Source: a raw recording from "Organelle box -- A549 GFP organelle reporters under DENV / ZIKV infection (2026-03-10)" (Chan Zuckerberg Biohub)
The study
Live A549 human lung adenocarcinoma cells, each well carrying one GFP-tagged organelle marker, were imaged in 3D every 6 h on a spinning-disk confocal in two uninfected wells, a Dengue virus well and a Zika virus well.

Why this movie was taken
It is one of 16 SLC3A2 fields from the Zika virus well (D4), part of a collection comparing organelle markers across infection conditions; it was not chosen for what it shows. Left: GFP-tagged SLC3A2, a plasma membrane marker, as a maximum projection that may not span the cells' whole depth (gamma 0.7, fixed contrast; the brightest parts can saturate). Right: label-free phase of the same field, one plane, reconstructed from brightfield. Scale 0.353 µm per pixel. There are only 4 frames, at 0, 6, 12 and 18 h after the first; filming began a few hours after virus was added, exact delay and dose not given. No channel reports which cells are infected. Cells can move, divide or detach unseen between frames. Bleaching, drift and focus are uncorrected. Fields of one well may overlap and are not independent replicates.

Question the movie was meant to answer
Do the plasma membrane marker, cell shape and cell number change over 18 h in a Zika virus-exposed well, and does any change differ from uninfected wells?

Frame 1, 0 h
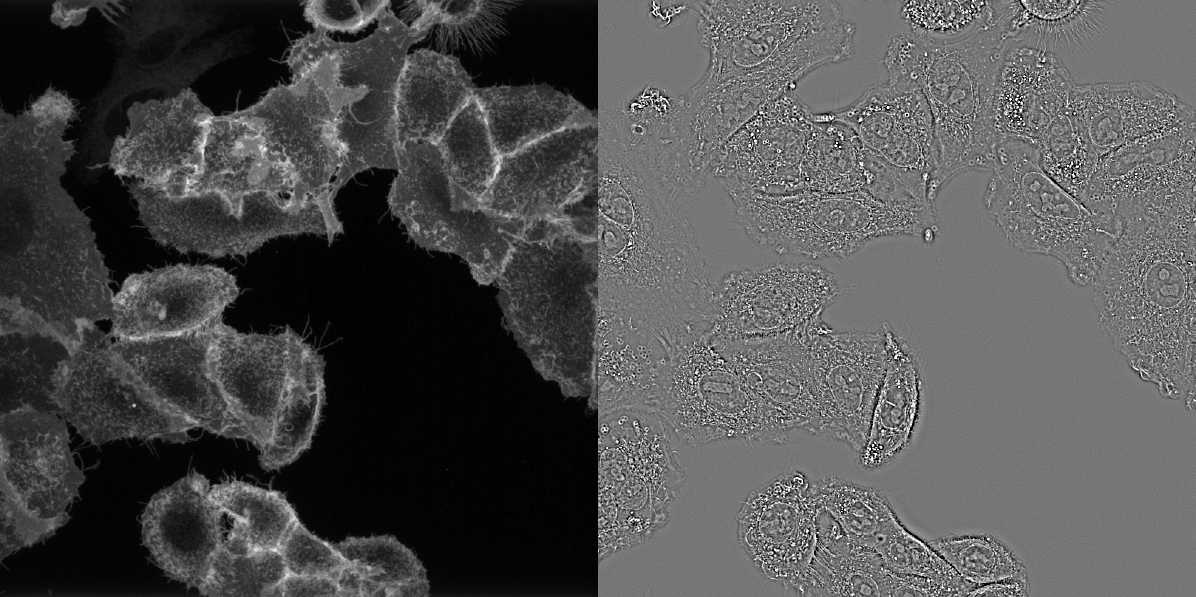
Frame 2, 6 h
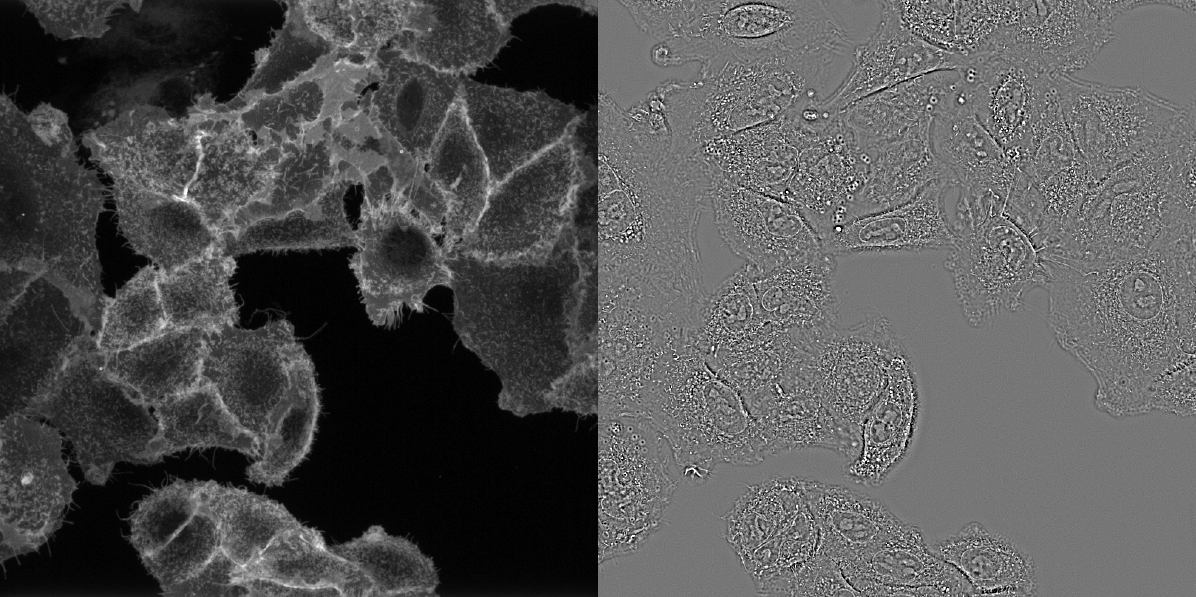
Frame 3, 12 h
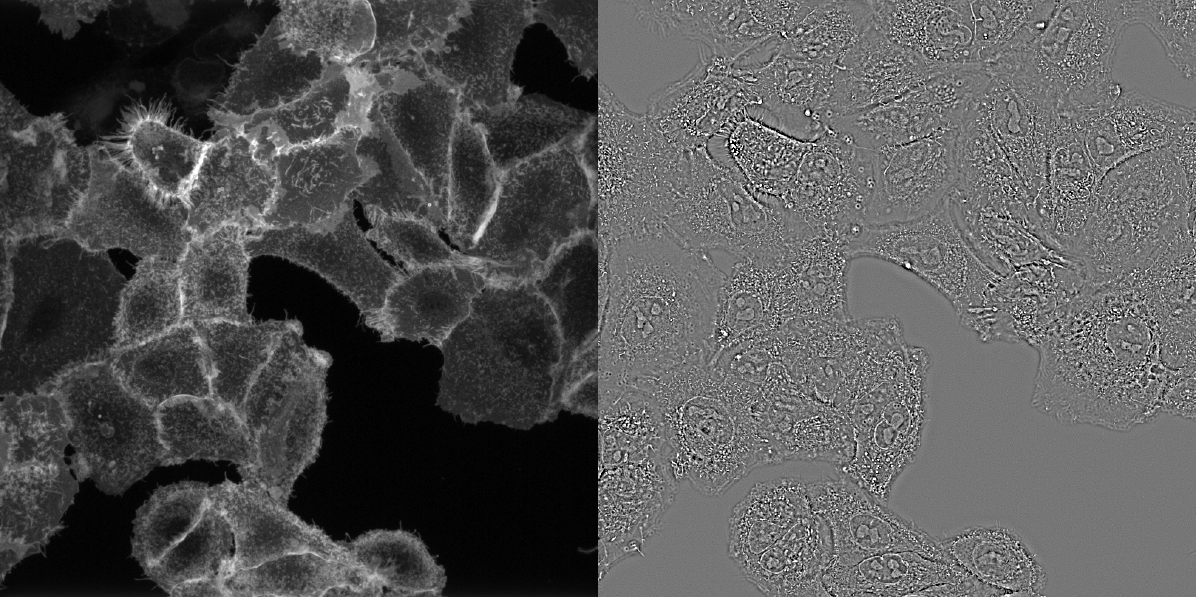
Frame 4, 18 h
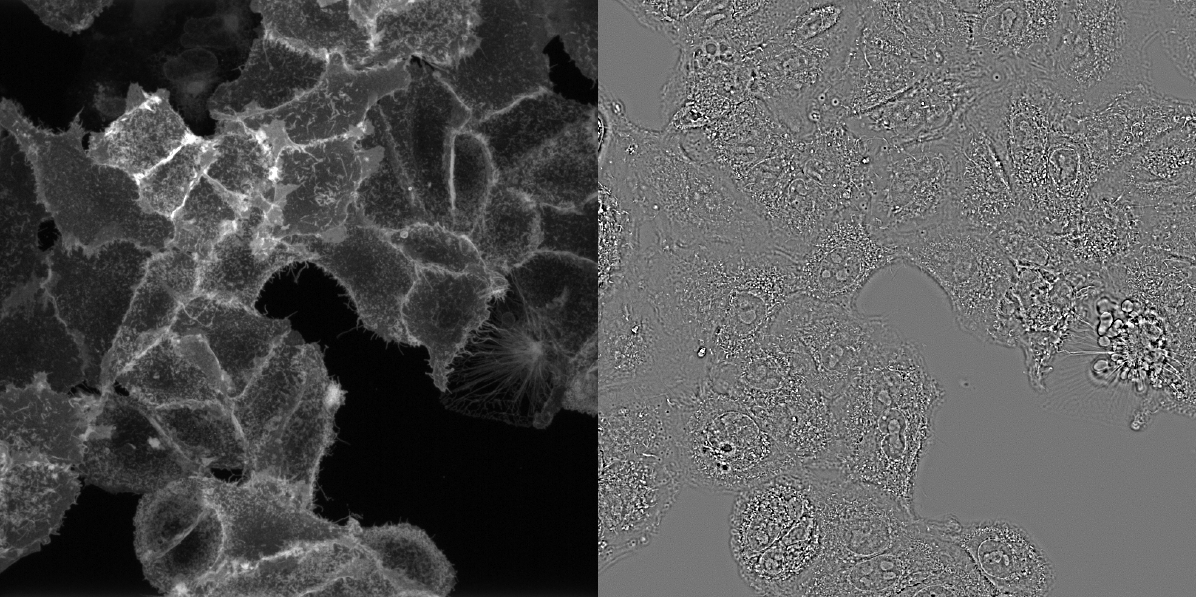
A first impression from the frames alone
Coarse granules or vacuole-like bodies appear in several non-adjacent attached cells within one 6 h interval, as one cell dies. At 12 h most of these cells have fine-grained cytoplasm in phase. By 18 h several separated cells contain coarse, high-contrast bodies, yet the labelled ones still keep SLC3A2 at their borders and remain spread. The notes treat these sites singly. Their near-simultaneous appearance at scattered sites, alongside a death, is what asynchronous or first-round viral cytopathology could look like: internal remodelling comes first and loss of surface marker only at collapse. Zika-induced ER vacuolation is known from other work, but lysosomes, lipid droplets, mitosis or a focus change could look the same, and infection is not reported here.

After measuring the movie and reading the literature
Granular cells are mixed; one has large vacuoles
The grainy-looking cells at 18 h are not one shared event, since similar grains occur in uninfected cells; only one of the four sites gained smooth, bubble-like vacuoles, and too few crowded uninfected cells were available to tell whether these come from the virus.

Tests that would decide this could not be run or came out weak. There is no infection marker, organelle stain or z-stack, and the vacuole contrast between virus and uninfected fields does not survive restriction to crowded tiles (6 of 27 against 0 of 7, p = 0.31).

The first reader grouped four sites as one event as a cell dies. The death is real (coarse texture 14.2 to 30.1). The grouping fails. The pair coarsens at 18 h (14.9 to 19.8) but was granular from 0 h and keeps its nuclei and visible SLC3A2 border. The left cell coarsens gradually; its dark bodies are present at 12 h, one inside an SLC3A2 ring. The small cells are at the 96th percentile at both times. Only the dim-cell site, 1 of 4, gains something qualitatively new: two or three smooth vacuoles up to about 4 µm. Those cells have almost no GFP, so they say nothing about surface retention. The dying cell had no large vacuoles at 12 h, so remodelling before collapse is not shown.

Granules are not specific to the virus wells. Both uninfected fields hold equally granular cells, with top scores of 21-26 at all times; uninfected tiles made up 6 of 14 coarse tiles at 0/18 h and 5 of 10 at 6/12 h. Against this reading, peak counts here rose from 9 to 15 between 12 and 18 h, while they stayed near 6 in uninfected fields.

Definite large vacuoles appeared in 8 of 36 virus tiles at 18 h (ZIKV_4 four, DENV_10 two, ZIKV_12 one, this field one), in 0 of 18 uninfected, 0 of 54 at 0 h, and 0 of 86 cell-rich tiles at 6-12 h. Early flavivirus vacuolation is possible, about 45%, with crowding or well health close behind. Labels were hidden but I had seen the movies, and tiles are not independent.

Could processing produce this? Phase is one plane, so bodies can enter or leave focus; flat fine texture argues against a field-wide shift only. The GFP maximum projection can overlay surface signal on a vacuole, so neither rings nor their absence prove a membrane's identity. Four frames 6 h apart make events look simultaneous.

The record reports no phenotype. Zika-induced ER-derived vacuoles and paraptosis-like death are established in PMC6971992, with vacuoles at 9-16 h in neural progenitors in PMC9555206. What is left as new is little: possible timing in A549 cells, cause untested.

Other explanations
Crowding, local culture health or well difference makes the vacuoles: about 35%. For: virus fields are denser (cell fraction 0.81-0.88 at 18 h against 0.60 and 0.78), and the density-restricted test is inconclusive. Against: uninfected crowded tiles show none (0 of 7, too few).
Spaces between or around cells rather than vacuoles: about 20%. For: some larger crescents, as in ZIKV_12 at 18 h, look like cell-in-cell spaces. Against: site c shows small closed rounds.
Plasma-membrane-derived vesicle (macropinosome-like): about 50% for the one ringed body of site b. ZIKV_4 at 12 h also shows ring-like GFP profiles, which counts against a purely ER origin there. Against: projection overlap cannot prove enclosure, and only an arc is seen at 18 h.
Focus or height change: a field-wide shift is unlikely since fine texture is flat; a local height change is possible at site a, about 30%; no z-stack.
Mitosis: not the cause for the pair, whose interphase nuclei and nucleoli are visible at 12 and 18 h.
Remodelling before collapse: not shown in the 1 death examined here; that cell had no large vacuoles at 12 h (coarse texture 82nd percentile), though it had become coarser than at 6 h (53rd), and the 6 h gap could hide later steps.

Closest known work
PMC6971992 (opened at the passages on vacuoles) is nearest: a review stating that Zika infection gives extensive ER-derived cytoplasmic vacuoles by time-lapse and electron microscopy and paraptosis-like death, citing Monel et al. 2017 (not opened; not returned by the searches). Same: large cytoplasmic vacuoles in Zika-exposed cells. Differs: vacuole origin and infection established there, not here.
PMC9555206 (opened in passages): membrane-delimited vacuoles in Zika-infected neural progenitors at 9 and 16 h, more at 72 h. Differs: cell type and electron microscopy.
PMC7697661 (abstract only): vacuoles in Zika-infected neural progenitors.
PMC11166935 (abstract only): label-free time-lapse of organelles in SARS-CoV-2 infection.
Left as new: at most the timing in live A549 cells with SLC3A2, untested as to cause.

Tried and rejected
Field-wide granularity as a virus readout: finds the dying cell but does not separate wells over time, and misses the vacuoles of site c. The first tile contrast (p = 0.04) used near-empty tiles and is withdrawn as support. Automatic dark-body detection also took ordinary texture (24 minima at 6 h), so only the deepest bodies were used. Searches on Dengue vacuoles in A549 and A549 granules gave nothing usable. Not possible here: z-stacks, antigen or organelle stains, all 16 Zika fields. A further folder (other10) was in the sandbox but not used, to stay within the five opened movies.

